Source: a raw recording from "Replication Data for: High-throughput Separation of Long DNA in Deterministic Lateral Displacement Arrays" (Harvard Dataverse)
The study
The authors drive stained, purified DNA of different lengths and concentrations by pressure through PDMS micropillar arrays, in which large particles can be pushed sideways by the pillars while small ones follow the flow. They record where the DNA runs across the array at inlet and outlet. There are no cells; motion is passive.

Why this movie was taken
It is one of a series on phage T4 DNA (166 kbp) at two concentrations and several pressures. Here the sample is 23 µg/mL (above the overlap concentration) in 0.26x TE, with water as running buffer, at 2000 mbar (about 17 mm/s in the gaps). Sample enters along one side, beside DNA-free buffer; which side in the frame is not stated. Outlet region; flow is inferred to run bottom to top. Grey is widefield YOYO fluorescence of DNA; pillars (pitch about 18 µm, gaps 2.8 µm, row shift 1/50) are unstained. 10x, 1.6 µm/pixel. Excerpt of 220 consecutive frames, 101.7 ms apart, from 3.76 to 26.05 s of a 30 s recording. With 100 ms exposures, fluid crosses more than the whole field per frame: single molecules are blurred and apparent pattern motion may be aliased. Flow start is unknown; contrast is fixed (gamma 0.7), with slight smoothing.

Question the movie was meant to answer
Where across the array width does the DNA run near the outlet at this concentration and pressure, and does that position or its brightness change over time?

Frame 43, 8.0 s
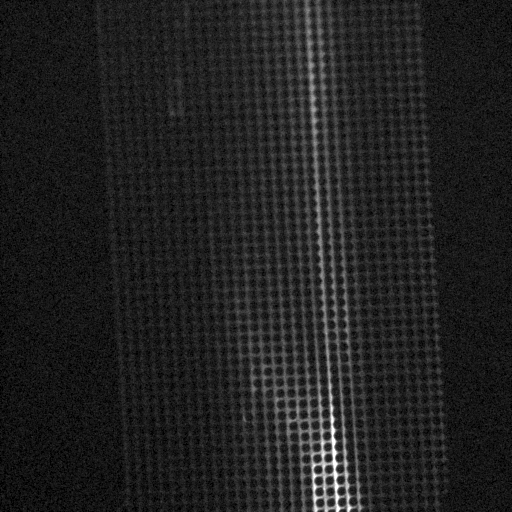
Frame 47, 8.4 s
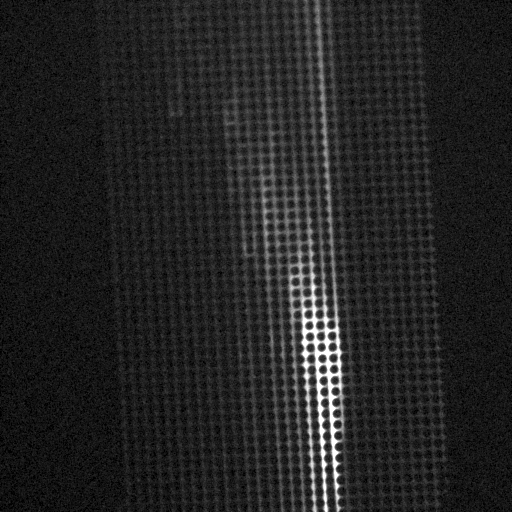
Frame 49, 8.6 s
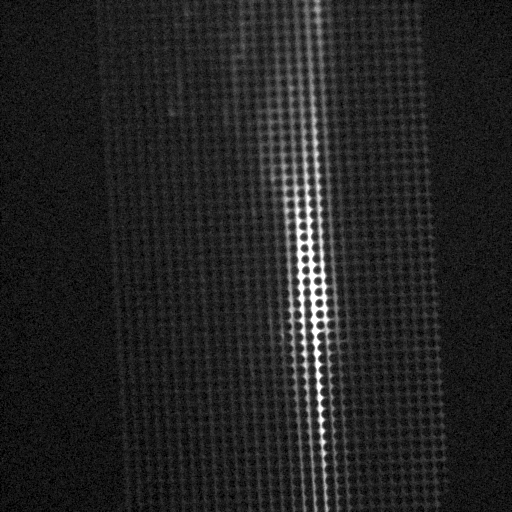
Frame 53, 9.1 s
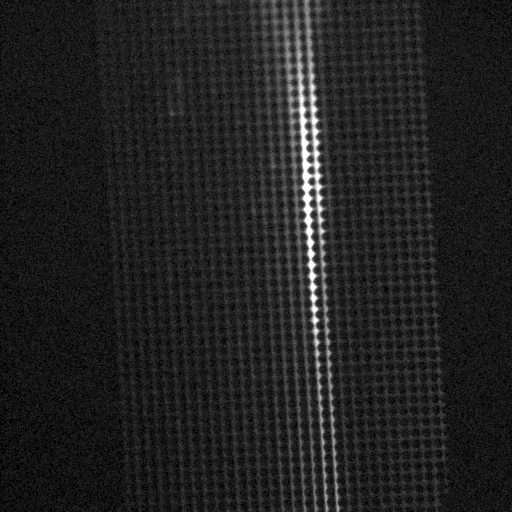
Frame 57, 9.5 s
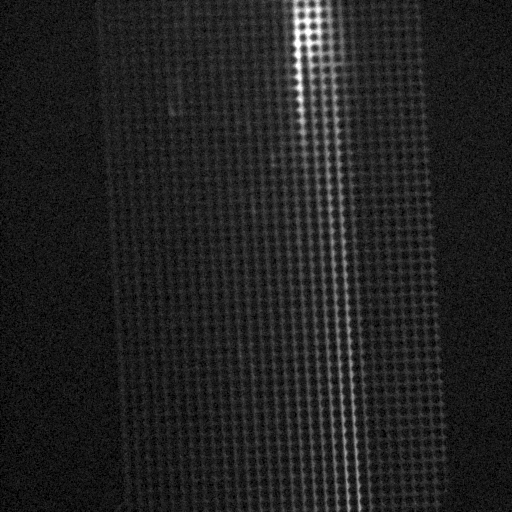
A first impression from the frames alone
A crowded DNA body creeps through the array at about one twentieth of the fluid speed. Seen: DNA fills the between-row spaces around several pillar columns at 8.0 s, moves downstream over successive exposures at roughly 0.5-1 mm/s, narrows to two lanes by 9.1 s, crowds again near the outlet at 9.5 s and leaves by 9.8 s. The stated fluid speed is about 17 mm/s. The supply upstream dims and moves right at 9.5 s while the body's tail stays in its old lane, so the body is not a snapshot of the current supply. Known: DNA waves with accumulation between pillars have been reported in other pillar arrays (PMC10603618). Inference: overlapping, stretched coils are exchanged between fast lanes and slow zones, so the crowded state travels slowly while molecules may pass through it. A loosely bound aggregate is the main rival.

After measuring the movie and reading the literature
Dense DNA patch creeps while neighbouring DNA races
In one movie of concentrated DNA driven through a pillar array, one of three dense DNA patches crossed the whole view at about 0.6 mm per second, while brightness changes in a neighbouring lane crossed it at several mm per second.

What is missing comes first. No movie here has tagged molecules, short exposures, or dilute DNA at 2000 mbar. The cause of the slow body and whether molecules pass through it are therefore untested.

What is seen: concentrated T4 DNA at 2000 mbar does not run as a steady stream. Three dense bodies enter the field in 22 s. One of the three, in frames 41-57, crosses it. It fills the quiet spaces between rows over four or five columns behind an oblique edge, narrows to two lanes and leaves. Its pooled front and tail move at 0.58 and 0.60 mm/s. The second body has a slow front too, 0.6-1.0 mm/s, but its tail disappears almost at once and it fades by mid-field. The third fades sooner and gives no usable speed. So the slow front holds in two of three bodies and a full slow transit in one.

The nominal 17 mm/s is the mean speed in the gaps, not the through-speed. Lower-pressure movies show DNA patterns at 0.55-0.65 of gap speed. In body-free windows of this movie, brightness changes cross 480 um within 0-2 frames in 21 of 21 lane-windows, about 4-11 mm/s. In the first body's three lanes the lag is 7 frames, while lanes 262, 273 and 328 stay at 1 frame and lane 317 slows to 2. The body thus moves at roughly 1/7-1/19 of the DNA stream, and the whole flow has not stalled.

Aliasing is unlikely because a fast feature would smear far beyond the observed edges. Saturation distorts brightness, not motion. Crowding at the outlet edge is ordinary, occurring in 59 of 220 frames.

None of four other movies shows such a body, but all are at much lower pressure, so they cannot separate pressure from concentration.

I favour a concentration wave of the elastic instability, about 0.65, because two of three bodies fade and parts of the first vanish in place. A dragged, transient entangled cluster remains a serious rival, supported by the first body's coherence.

The source paper already reports this instability, a single wave peak at the same condition (Fig. 4C caption), and transient super-molecules as a cause. Related papers describe accumulation and propagating waves. What is left is a speed for one body, one further front, and the contrast with fast neighbours. The group's first wave paper could not be opened and may hold a wave speed.

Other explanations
1. Transient entangled cluster ('super-molecule') dragged through the pillars: about 0.28. For: equal front and tail speeds, coherence, brightness; proposed in the source paper. Against: narrowing, widening, fading of 2 of 3 bodies. Not separable from a wave without tagged DNA.
2. Aliasing of fast pulses: under 0.03. At 4-11 mm/s a feature smears 250-690 px in 100 ms; the tail edge is 74-111 px wide.
3. Global slowing (pressure dip, clog): about 0.03. Lanes 262, 273 and 328 keep a lag of 1 frame during the event; 317 slows to 2 frames, so some local slowing beside the body is possible.
4. Snapshot of changing supply carried at stream speed: under 0.02 (lag 7 frames against 0-2).
5. Outlet-edge crowding as part of the body's own dynamics: not specific; it recurs without a body, and patterns slow near the outlet end in the 100 and 200 mbar movies.

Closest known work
Nearest: PMC9611613 (opened), the source itself, reports the instability and a single wave peak at this condition. What is left as new is only a speed for one such body relative to its neighbours.
PMC10603618 (opened, results sections read): lambda DNA 400 ug/mL, triangular pillars; propagating wavefronts with accumulation between pillars and vortex collapse, about 1 Hz. Same kind; different DNA, geometry and uniform feed; no wave speed relative to flow in the text read.
PMC10893274 (opened, large parts read): quadratic, hexagonal, disordered and sparse arrays; waves, blob growth and shedding. Same kind; no longitudinal wave speed found in the text read.
DOI 10.1039/D2LC01051H (the group's first wave paper): could not be opened; likeliest place for a wave speed.
PMC6368571 (not opened, abstract): elastic stress waves between two obstacles; not a slow dense body.

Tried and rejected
Went against the reading: event 3 gave no consistent speed; event 2 tails and event 1 tails at 278 and 284 vanish nearly at once; fronts there read up to 1.79 mm/s; lane 317 slows to 2 frames during the event; lanes 273 and 317 correlate only moderately (0.55, 0.65). Windows around event 2 give mixed lags of 2-7 frames in body lanes.
Rejected: aliasing (edge width), global stall (lanes 262, 273, 328). Mass balance not usable because of saturation. Stuck DNA left behind (streaks) inconclusive when quantified. Single-blob half-maximum tracking was unstable at the field edge and replaced by per-row arrival times.
Data handling: display gamma was inverted; clipping inflates apparent body width and flattens its peak but cannot create motion; consecutive frames were used with no projection; the 22 s excerpt limits the event count to 3.

